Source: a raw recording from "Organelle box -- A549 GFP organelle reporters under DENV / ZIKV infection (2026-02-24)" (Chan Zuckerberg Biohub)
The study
Live A549 human lung adenocarcinoma cells, each well carrying one GFP-tagged organelle marker, were imaged in 3D every 6 hours on a spinning-disk confocal in two uninfected wells, a dengue-infected well and a Zika-infected well. It is a general imaging collection. With this marker there are 17 uninfected fields (wells A4, B4), 9 dengue fields (C4) and 9 Zika fields (D4).

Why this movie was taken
It is one uninfected control field, from well B4, for comparison with infected wells; nobody chose it for what it shows. Left: GFP-tagged ATG101, a marker for autophagosome formation sites, as the archive's maximum projection, which may not span the full cell depth (gamma 0.7, fixed contrast; the brightest parts can saturate). Right: label-free phase, one plane, same field. 0.352 µm per pixel. Only 4 frames, at 0, 6, 12 and 18 h after the first frame, so cells can move, divide or detach unseen between frames. No correction for bleaching, drift or focus was added. Fields of one well may overlap and are not independent replicates. Virtual-stain channels are not shown.

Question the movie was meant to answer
Without virus, how do the ATG101 signal and the cells' number, shape and arrangement compare across 18 h, and do they change?

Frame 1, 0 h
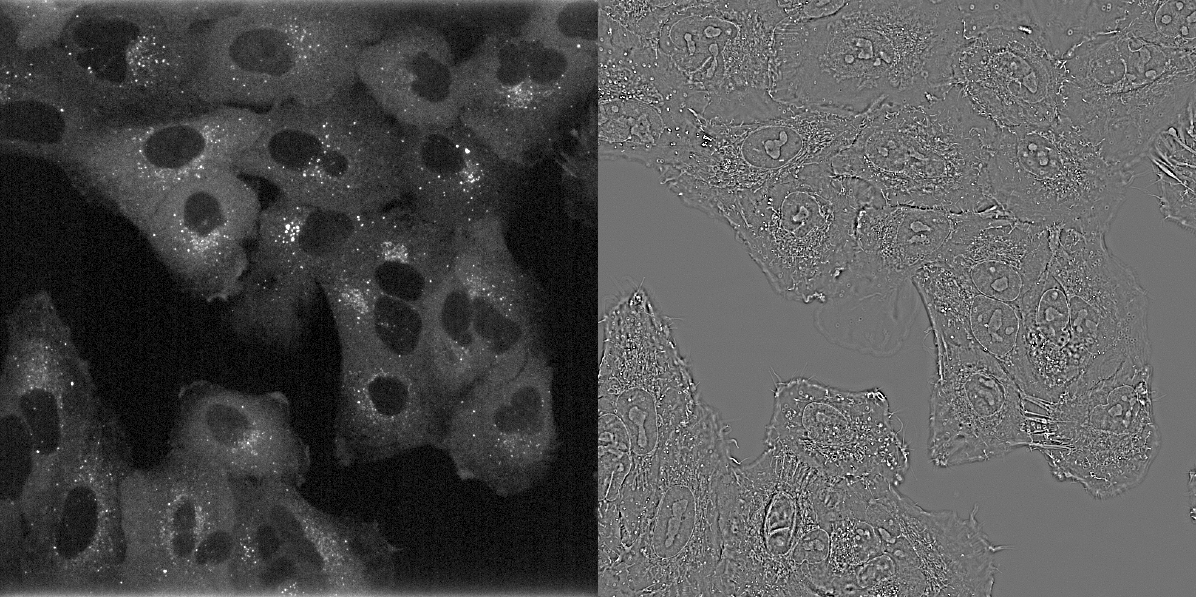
These A549 lung carcinoma cells carry GFP-tagged ATG101, which binds ATG13 in the ULK1 complex alongside FIP200. In other work, this complex is largely cytosolic in fed cells; when autophagy is induced, it gathers at ER-associated sites and helps start phagophore formation, typically for minutes. Four frames 6 h apart can therefore compare each cell's state but cannot follow individual initiation events. Without virus, the field asks how much the signal and the cell layer drift by themselves as cells grow, crawl and use up medium.

At the start, most ATG101 is spread through the cytosol and largely kept out of the nuclei. Nearly every cell also holds puncta, often clustered on one side of the nucleus, probably near the centrosome and Golgi. Some may be basal initiation sites, but the larger, brighter clump in one cell beside the gap could equally be tagged protein in lysosomes, aggregates or autofluorescence; one marker cannot separate these.

The cells form spread, subconfluent islands with intact nuclei and prominent nucleoli, and none is clearly rounded for mitosis. Cells bordering open substrate extend ruffled edges, and one pushes a broad, thin lamella into the gap, so the sheet has room to spread. Several closely paired nuclei suggest recent division or binucleate cells.

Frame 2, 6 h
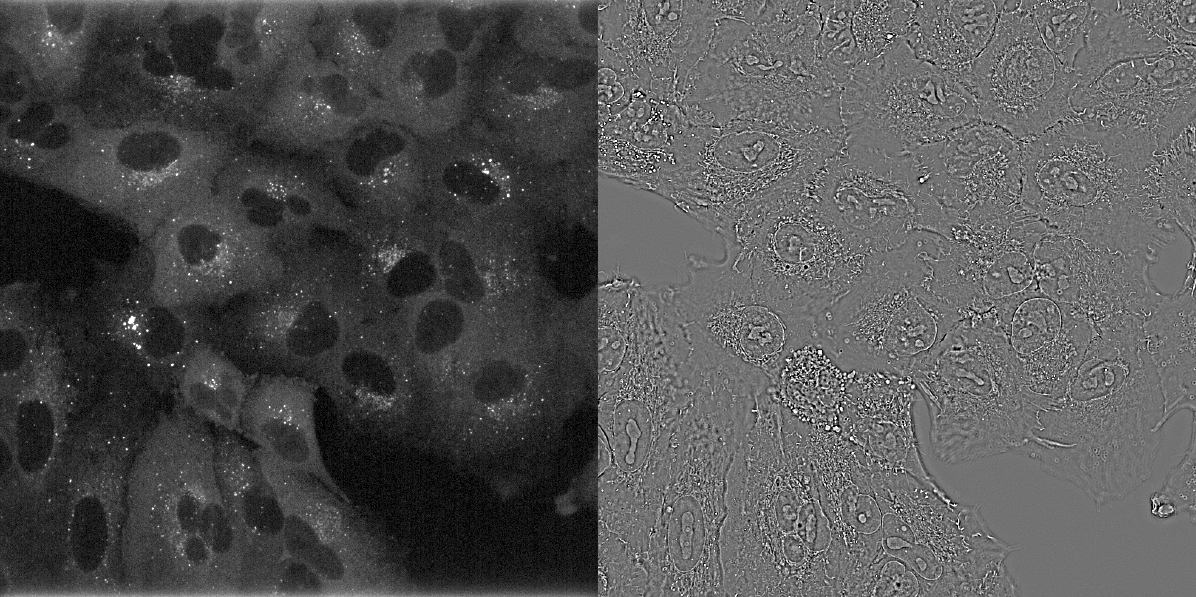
The islands have spread into the open substrate and joined across the central gap, as uninfected epithelial cells with free edges do; bare substrate falls from about 22% to 9% of the field. The cell that carried the bright clump probably also owned the broad lamella: a nucleus with a similar clump on the same side now lies roughly 65 µm further into the former gap, about 11 µm/h if it is the same cell. Neighbours have flattened into thin sheets around it, leaving smaller clearings.

If that match is right, the clump lasting 6 h fits lysosomes, aggregates or autofluorescence better than single initiation sites, though repeated formation there remains possible. Elsewhere ATG101 stays cytosolic with perinuclear puncta, and nothing suggests a surge of induced autophagy. The punctate signal per area of cell has instead dropped by about 30%. About half of that drop comes from the same cells covering more ground; the field's total punctate signal falls only about 14%, much like the cytosol, which is roughly 17% dimmer. Thinner spreading or bleaching could explain both without protein loss.

Two compact, granular cells sit where one ruffled cell was. They could be daughters of an unseen division or cells crowded together; their texture could also mean stress.

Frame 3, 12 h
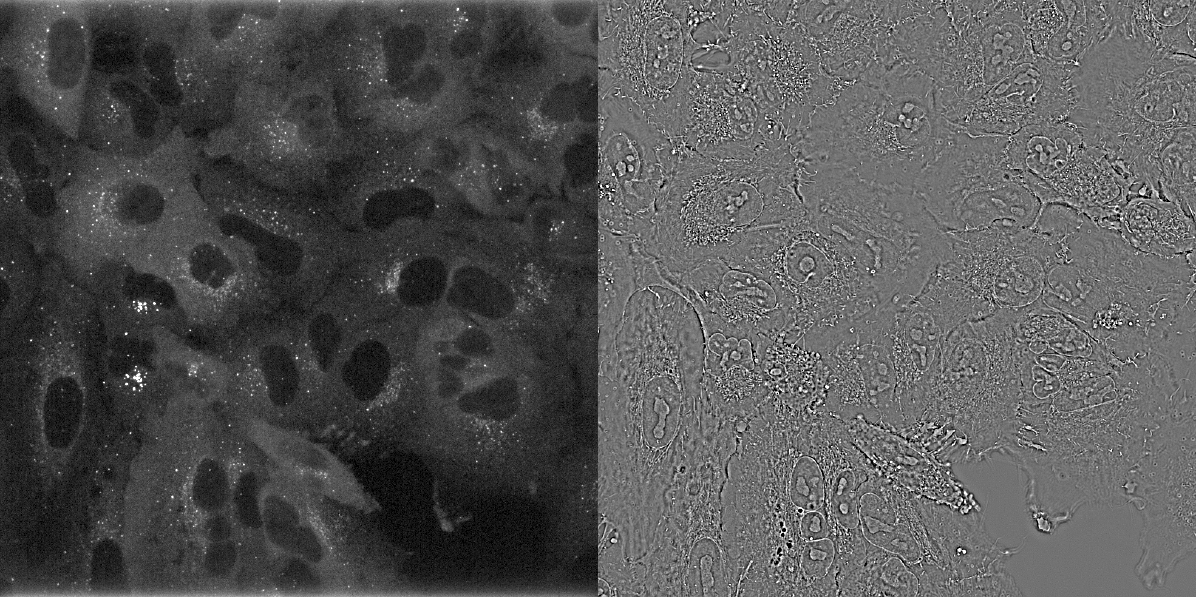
The cell with the bright ATG101 clump has probably divided unseen: where one such nucleus lay, two now sit about 25 µm apart, each with a similar clump on the same side. If so, both daughters received some of it, and surviving mitosis would fit long-lived lysosomes, aggregates or autofluorescence better than initiation sites. The material was not merely shared out, however: the two clumps together carry about 1.4 times the earlier one's signal, with the brightest parts saturated. Either the vesicles were replenished, or the second cell crawled in or formed its own clump.

Thin cytoplasm now covers the clearing beside the clump pair and the larger opening has shrunk, leaving about 4% of the field bare, so the layer is still closing by spreading, and probably by proliferation. One of the two compact cells seems to persist, still granular. The other has probably stretched into the spindle-shaped cell bordering the remaining gap, which argues against imminent death for that one.

Across the layer, several unequal nuclear lobes are crowded together where two cells each had one fairly smooth nucleus at 6 h. The lowest nucleus, with its puncta alongside, is probably one of those cells unchanged. The lobed profiles above it would then come from the other, perhaps through an unseen, imperfect division that left lobed daughter or sister nuclei. A cell in the lower island keeps three unequal nuclei and has gained phase-dark droplets beside them, possibly lipid or vacuoles.

ATG101 otherwise remains cytosolic with perinuclear puncta, again without a field-wide surge.

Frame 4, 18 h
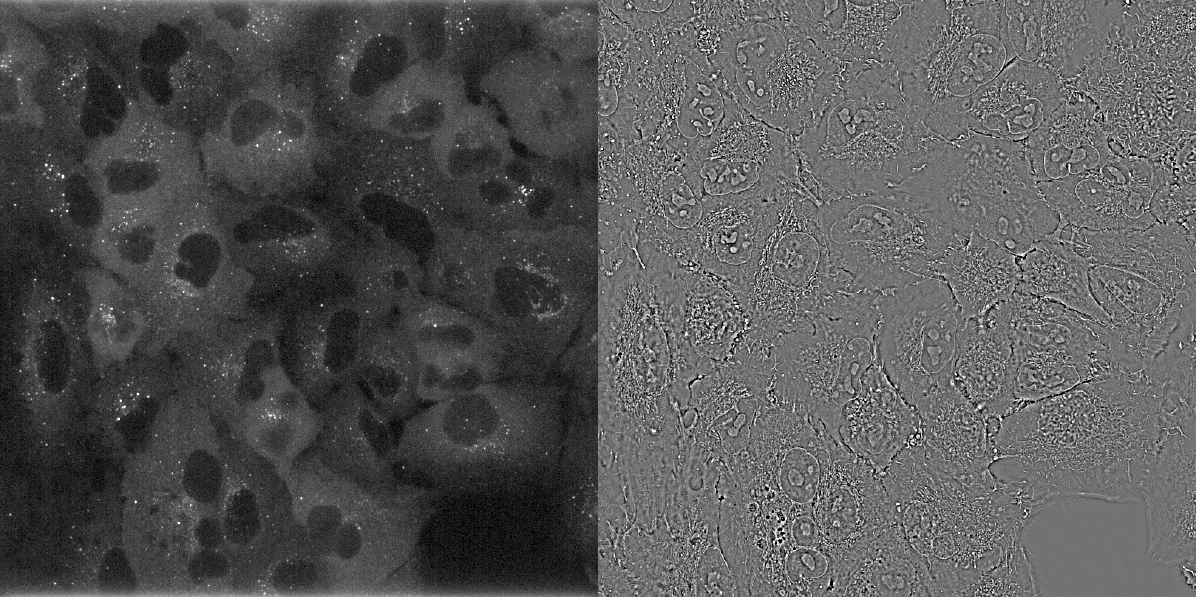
The layer is nearly confluent, but closure has almost stalled in this interval: bare substrate goes only from about 4% to 3% of the field. Cells sealed the narrow arm of the opening beside the former spindle cell, while the rest stayed as a pocket edged by thin, smooth-margined cytoplasm. Several smaller, granular cells with brighter cytosol sit wedged between flat neighbours, probably from crowding and unseen division, with thickness raising their signal. The lower-island cell with three unequal nuclei persists, as it has since at least 6 h, so this abnormality is compatible with 12 h of survival; its phase-dark droplets remain too.

Neither very bright ATG101 clump remains. The two cells may have moved apart, since two nuclei in dim cytosol now carry looser, dimmer puncta, but their identities are uncertain. If the match holds, dispersal argues against one rigid aggregate and suits separate vesicles such as lysosomes; focus or projection depth could also contribute.

One cell on the far side of the layer shows beaded, curved strands of signal along and over one end of its nucleus, which phase shows to be creased; this could be ATG101 on membranes or cytoplasm in nuclear folds.

Elsewhere the cytosolic-plus-puncta pattern holds, but the puncta have thinned out. Their signal per area of cell is about half that at the start, and the brightest ones are about half as many, while cytosol has held steady since 6 h. Spreading, bleaching of the brightest vesicles or lower basal initiation in a crowded layer could each contribute. Thus without virus ATG101 drifts toward fewer bright puncta rather than toward induction.

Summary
ATG101 binds ATG13 in the ULK1 complex. In other work, the complex is largely cytosolic in fed cells and gathers briefly at ER-associated sites to start phagophores when autophagy is induced. At 0 h these uninfected A549 cells held ATG101 in the cytosol, largely outside nuclei, with puncta mostly beside the nucleus, some perhaps basal initiation sites. The cells formed islands with ruffled free edges. By 6 h they had flattened and bridged the central gap. Bare substrate fell from about 22% of the field to 9% at 6 h and 4% at 12 h, then hardly changed, leaving one pocket at 18 h. Cells closed the gap mainly by spreading and crawling, probably helped by divisions missed between frames, because nuclei became more numerous. Compact, granular cells appeared from 6 h and were wedged among flat neighbours by 18 h. A very bright clump, seen at 0 and 6 h, was probably represented by two at 12 h and by none as bright at 18 h. The cytosolic-plus-puncta pattern held, but bright puncta became sparser.

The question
The movie answers partly. Comparing 0 with 18 h, nuclear profiles rise from about 30 to the low or mid-40s by rough count, but cell entry and multilobed nuclei blur the cell number. Cells change from islands with open edges to a nearly confluent layer with mixed flat and compact shapes; 6 and 12 h show the transition. ATG101 stays cytosolic with perinuclear puncta in all four frames, without a field-wide surge. Its cytosol dims by about 17% by 6 h and then stays level. The punctate signal per area of cell falls further, to about half by 18 h, and three other uninfected fields, from this and another well, show falls of about 40 to 50%. Controls therefore drift downward by themselves. Spreading dilutes the puncta and bleaching may dim them; crowding could also lower basal initiation, as dense cultures of other cell types form fewer autophagosome precursors [PMC6063886], but this movie cannot separate these causes. Brief initiation events and autophagic flux cannot be read, and one field cannot represent the wells.

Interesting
1. The bright ATG101 clump probably persisted for 6 h, passed through an unseen division to both daughters, and then dispersed. This suits lysosomes or other vesicles better than single initiation sites. The pair at 12 h together outshone the single clump, so vesicles were replenished or the second clump arose separately. Confidence is low to moderate, because identities are inferred. Imaging every few minutes with LAMP1, FIP200 and WIPI2 markers, plus untagged cells for autofluorescence, would test it.

2. Several cells carry multilobed or unequal nuclei; one in the lower island probably keeps its cluster from 6 to 18 h. Another lobed group appears between 6 and 12 h where a single smooth nucleus probably lay, as an imperfect division could produce. Faulty mitosis may leave viable polyploid cells. The shapes are clear, their origin uncertain. Histone and lamin labels with frequent imaging would show how they arise, and parental A549 cells whether the tag matters.

3. One cell at 18 h has beaded, curved ATG101 strands along and over a creased nucleus. They could mark ER or nuclear-envelope membrane, or cytosol in nuclear folds. Confidence is low: one cell, one frame, in projection. Individual confocal planes with lamin and ER markers, then correlative electron microscopy, would separate these.

